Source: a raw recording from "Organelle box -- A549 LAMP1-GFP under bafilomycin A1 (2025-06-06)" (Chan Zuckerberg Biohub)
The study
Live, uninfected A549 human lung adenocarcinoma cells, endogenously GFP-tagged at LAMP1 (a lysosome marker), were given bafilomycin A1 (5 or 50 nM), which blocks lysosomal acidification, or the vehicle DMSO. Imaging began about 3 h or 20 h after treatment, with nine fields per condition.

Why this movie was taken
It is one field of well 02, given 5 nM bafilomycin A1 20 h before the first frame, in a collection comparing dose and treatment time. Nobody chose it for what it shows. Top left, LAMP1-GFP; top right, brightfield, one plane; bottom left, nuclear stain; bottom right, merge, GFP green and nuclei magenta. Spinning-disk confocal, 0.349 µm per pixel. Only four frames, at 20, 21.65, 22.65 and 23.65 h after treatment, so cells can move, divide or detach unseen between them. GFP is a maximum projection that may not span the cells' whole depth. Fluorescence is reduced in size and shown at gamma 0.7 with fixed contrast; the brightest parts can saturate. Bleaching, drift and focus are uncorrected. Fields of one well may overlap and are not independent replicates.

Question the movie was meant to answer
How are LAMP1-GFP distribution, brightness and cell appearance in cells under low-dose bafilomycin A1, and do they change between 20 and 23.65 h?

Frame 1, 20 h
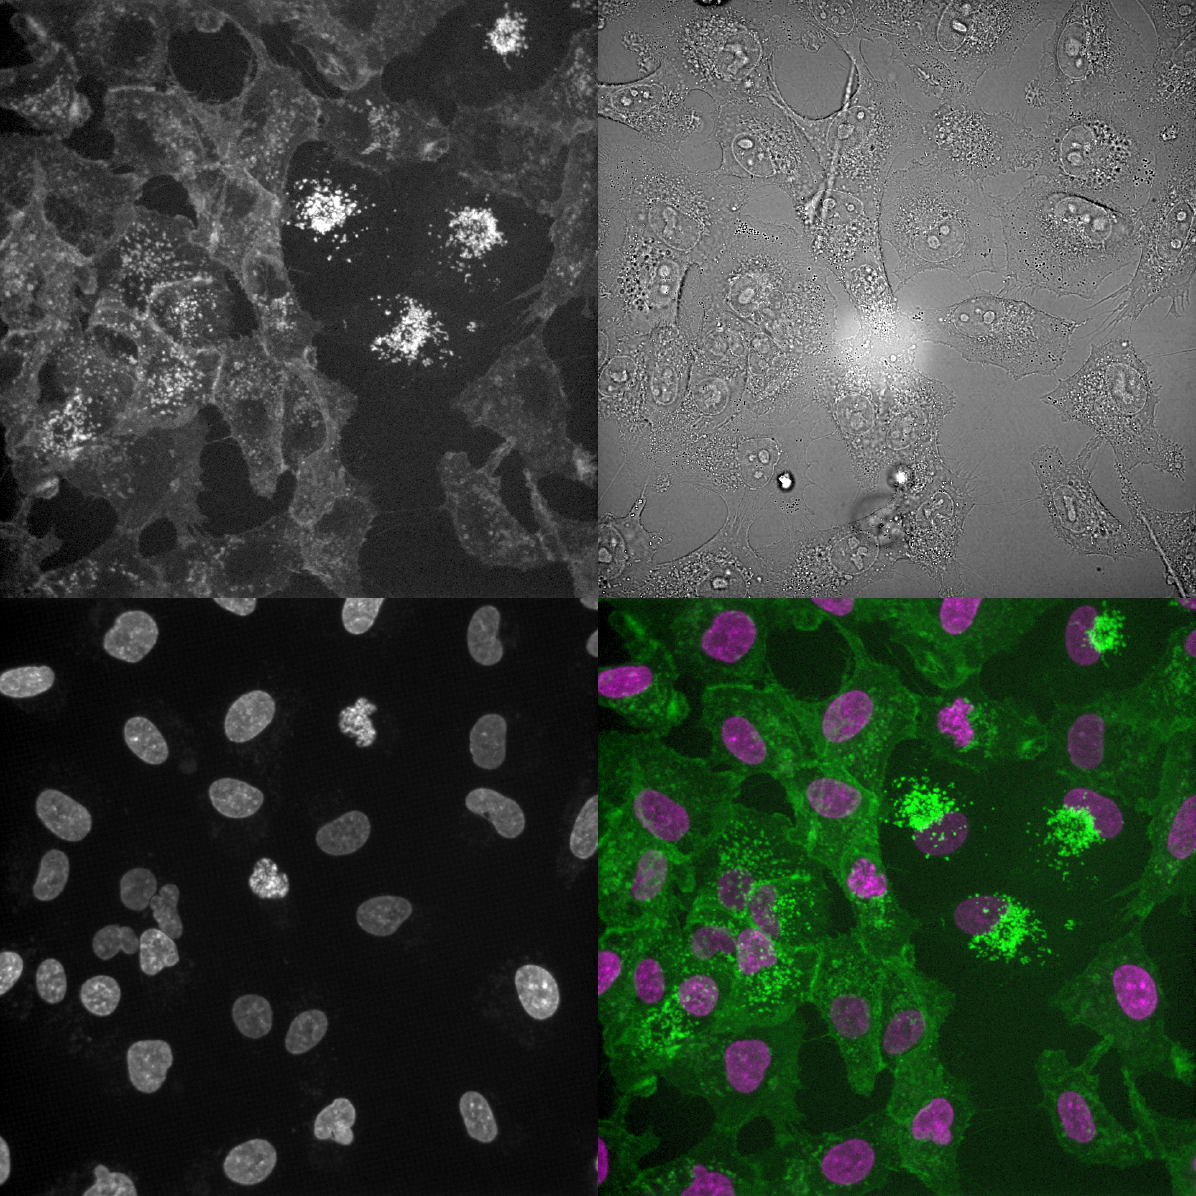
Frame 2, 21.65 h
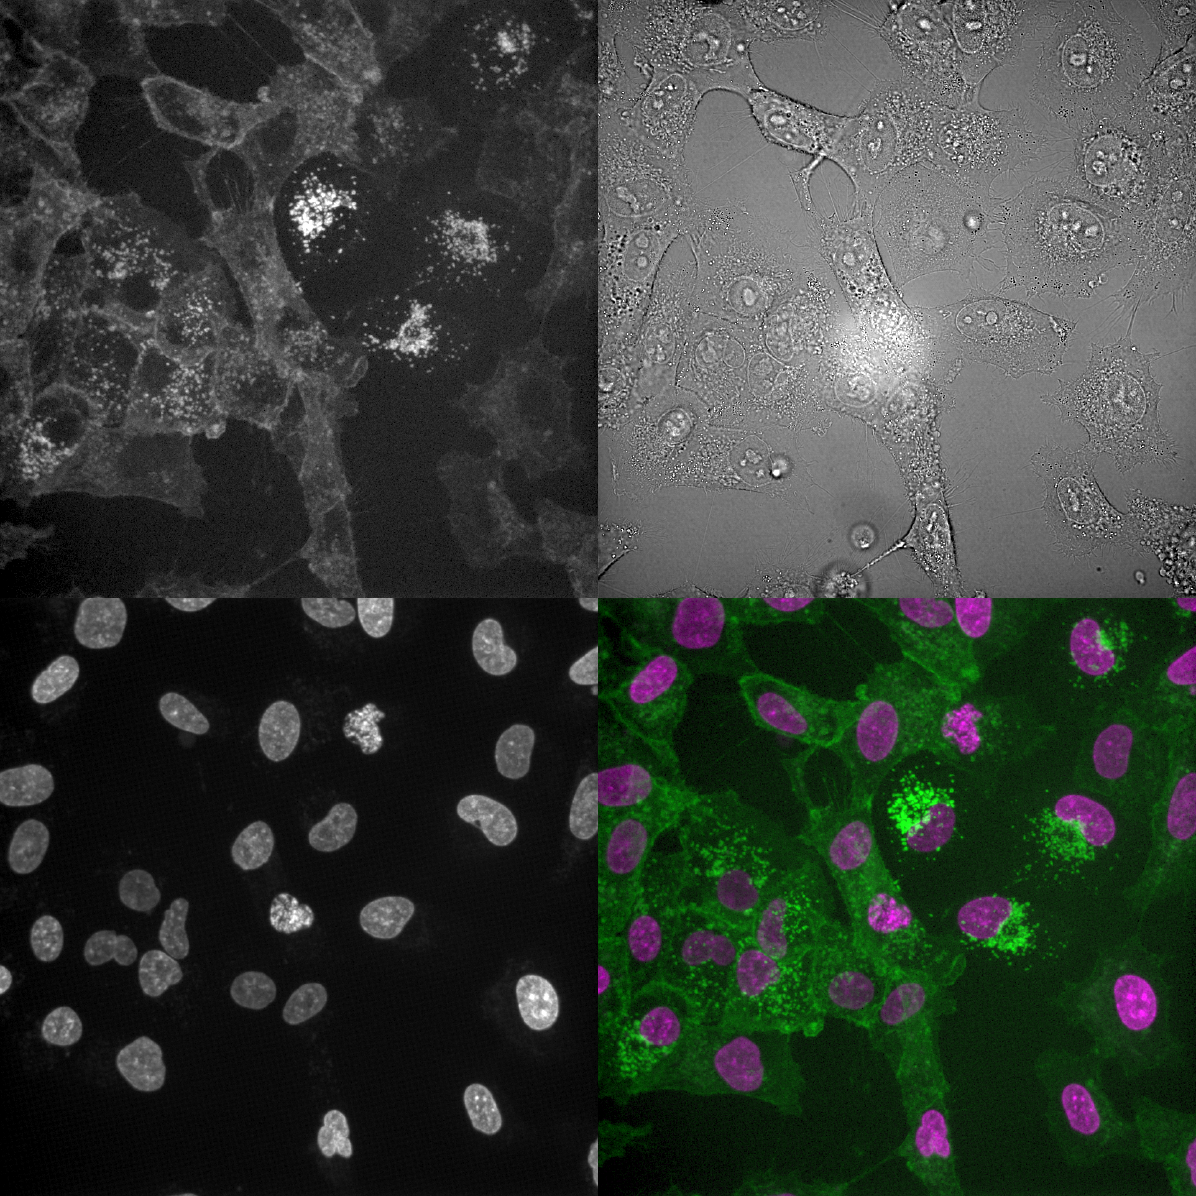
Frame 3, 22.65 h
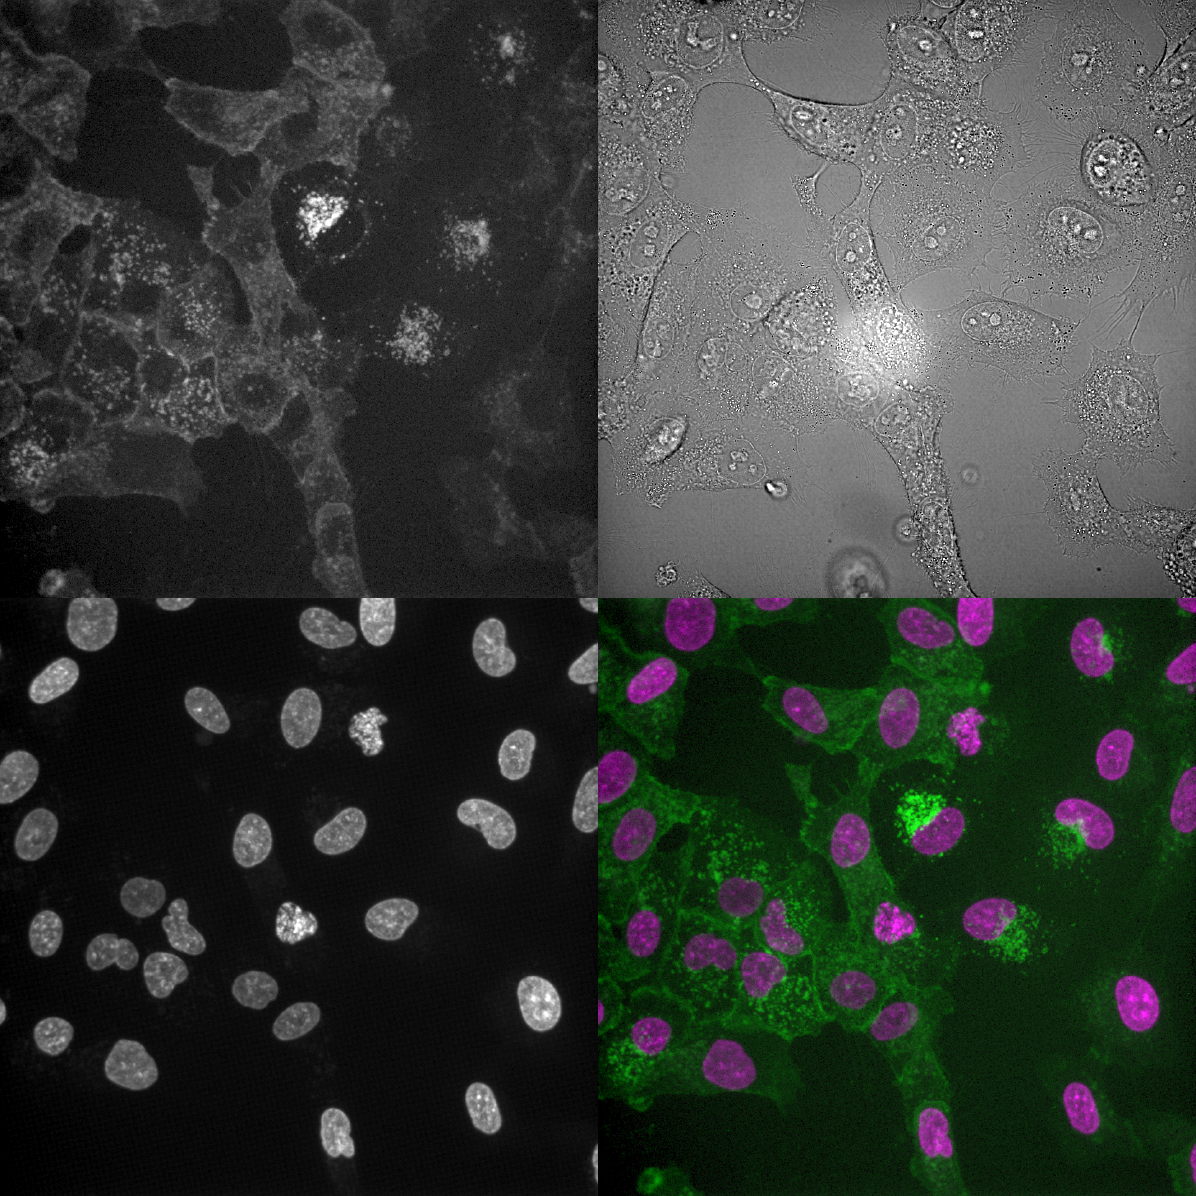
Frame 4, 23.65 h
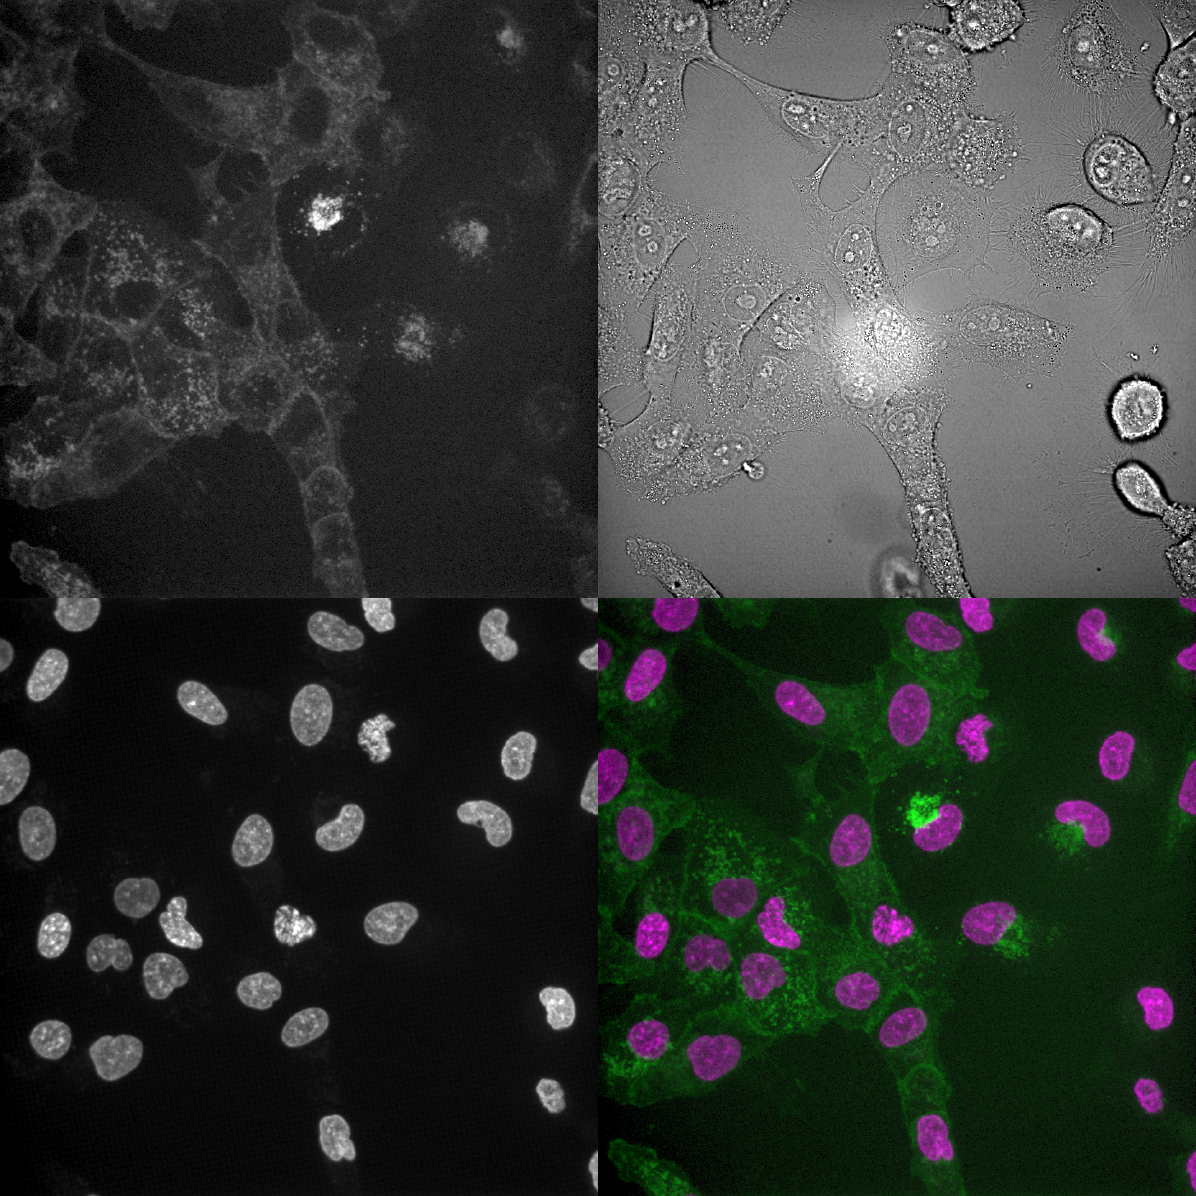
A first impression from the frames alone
Two stable LAMP1 states in one field: perinuclear puncta with almost no edge signal, or dim puncta with edge-traced signal. Seen: four cells hold intense LAMP1-GFP clusters in otherwise dark cytoplasm, while most others show a diffuse, edge-tracing signal with weak puncta. No cell visibly switches state over 3.65 h. The four lie near each other and mostly lack broad contacts with the sheet. From the notes: strong puncta lie near about 90% of nuclei in DMSO fields but only 19 to 43% in the three 5 nM fields. Established: LAMP1 reaches lysosomes partly by way of the plasma membrane, and blocking the V-ATPase can disturb trafficking and exocytosis. Inference: low-dose bafilomycin may move LAMP1 from lysosomes to the surface in an all-or-none way, with a non-responding or recovered minority. The four could also be a clone carrying more tagged protein, or cells whose state depends on contact. Each condition was seen in one well.

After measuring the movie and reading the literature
Uneven lysosome-marker patterns, two states not shown
In one field of lung cancer cells kept for 20 hours in a low dose of a lysosome-blocking drug, 4 of 27 measured cells hold the lysosome marker almost only in bright clusters beside the nucleus, but 5 others have strong clusters and edge signal together and untreated cells also vary, so a clean two-way switch is not shown.

What was not tested comes first. There is no antibody, pH probe, untagged line or replicate well, so the location of the edge signal, its cause, and any effect of drug are inference.

LAMP1 is a lysosomal membrane protein that mostly passes through the plasma membrane before reaching lysosomes. The first reader proposed that low-dose bafilomycin splits cells into two stable states: bright lysosomes without edge signal, or edge signal with weak lysosomes.

The striking cells are real. In frame 1, 4 of 27 measured cells carry dense clusters and no traced edge, even at high gain. Three are visibly wide and flat in brightfield, with lamellae barely above bare gaps. The maximum projection may exaggerate this, since thin cells contribute less membrane than thick sheets; it cannot create the clusters.

Two states are not shown. Five of the 27 cells have strong puncta together with diffuse signal, and puncta and diffuse signal are not inversely related. Mixture fits give no clear answer: puncta strength prefers one component, the puncta-to-diffuse ratio prefers two here and in DMSO, and simulated minorities of this size are often missed. Bimodality is therefore undecided.

The pattern's frequency depends on the cutoff. By a strict one, 4/27, 0/27 and 1/20 cells qualify in three 5 nM 20 h fields, 1/19 in DMSO, 2/19 at 5 nM 3 h and 0/37 at 50 nM. By a looser one, DMSO has 6/19 and 3 h has 9/19. The four cells could thus be less-affected cells, which speaks partly for the reader's idea of a minority.

Stability is weakly tested. The four stay clustered, but fall to 15-43% of their starting signal. GFP also fades in DMSO, which suggests bleaching; frame 1 is clipped and right-hand cells blur later.

Across fields, median puncta are lower after 20 h at 5 nM (165-206) than in DMSO (369) or at 5 nM 3 h (343). Diffuse signal is not higher at 5 nM than in DMSO (36 v 39, p 0.40), so movement to the surface is unsupported at this dose; it is higher at 50 nM. Each condition is one well.

I favour graded cell-to-cell variation, perhaps a small clone or unusually flat cells (about 65%). A less-affected minority remains possible (about 17%), contact dependence about 10%, and autofluorescent untagged cells about 8%. The nearest opened paper found more LAMP1 staining after 48 h at 5 nM in another cell line, as means. What is left as new is only the per-cell pattern. The record has no paper. Surface and total LAMP1 staining with a pH probe in the same cells would decide it.

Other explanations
A less-affected or resistant minority, graded or all-or-none: for, the four keep DMSO-like puncta, and high-P low-E cells (E<30) are common in DMSO (6/19) and at 3 h (9/19) but only 6/74 after 20 h at 5 nM; against the all-or-none form, 5/27 intermediates and no rise in diffuse excess at 5 nM. About 0.17 (all-or-none part about 0.08). 
Contact or density: for, the four have only 0-2 nuclei within 90 px, and puncta/diffuse ratio falls with neighbours in 1 of 3 5 nM fields (rho -0.63, p 0.003); against, no relation in the main field (+0.18, p 0.36) or the third (+0.22, p 0.28), and P rises with neighbours in the main field (+0.70), probably partly from neighbour leakage. About 0.10. 
Untagged cells with autofluorescent granules: for, spread areas nearly without diffuse GFP; against, no matching granules evident in the nuclear channel and granules look like DMSO LAMP1 puncta. No untagged control. About 0.08. 
Display artefact making the classes: the maximum projection can sharpen the contrast, because flat cells add little out-of-plane membrane while thick, crowded sheets sum more edge and diffuse signal; gamma 0.7 and clipping compress the brightest puncta. It cannot create the bright clusters, but could exaggerate the missing edge. Z-stacks were not available to test this; it is included in the shape explanation above.

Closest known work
Nearest: PMC11435809 (passages opened), 5 nM bafilomycin for 48 h in TZM-bl cells. Same: dose and LAMP1 readout. Differs: anti-LAMP1 staining rose and is given as means; here GFP puncta are dimmer and cells differ. Left as new: only the per-cell pattern in 4 of 27 A549 cells, of untested cause. 
PMC5703614 (passages opened): V-ATPase inhibitors including 5 nM bafilomycin in PC-3; larger, more numerous LAMP1 lysosomes and altered Golgi and recycling traffic. No per-cell classes in the passages. 
PMC13193097 (passages opened): newly made LAMP1 passes via the plasma membrane; Arl8b or AP-3 loss raises surface LAMP1. Same possible route; no bafilomycin result in the passages read. 
PMC12393879 (abstract only): C-terminal GFP changes trafficking of emerin, a different protein; a caution about tags.

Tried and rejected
Dim nuclear stain as a marker of punctate cells: rho -0.35, p 0.07 here, -0.10 and -0.25 in the other 5 nM fields; not kept. Nuclear area: no consistent relation. Spatial clustering: p 0.09, post hoc. Neighbour count: inconsistent across three fields. A mis-set patch inside a cluster (A_cyt2) was discarded. Folder other6 was on disk without my opening it; view refused, identity unconfirmed; numbers printed in checks are not used. My first draft treated the single-component fit as refuting two states and said the other 5 nM fields had only one similar object; the power test and the cell counts do not support those wordings and they are corrected.

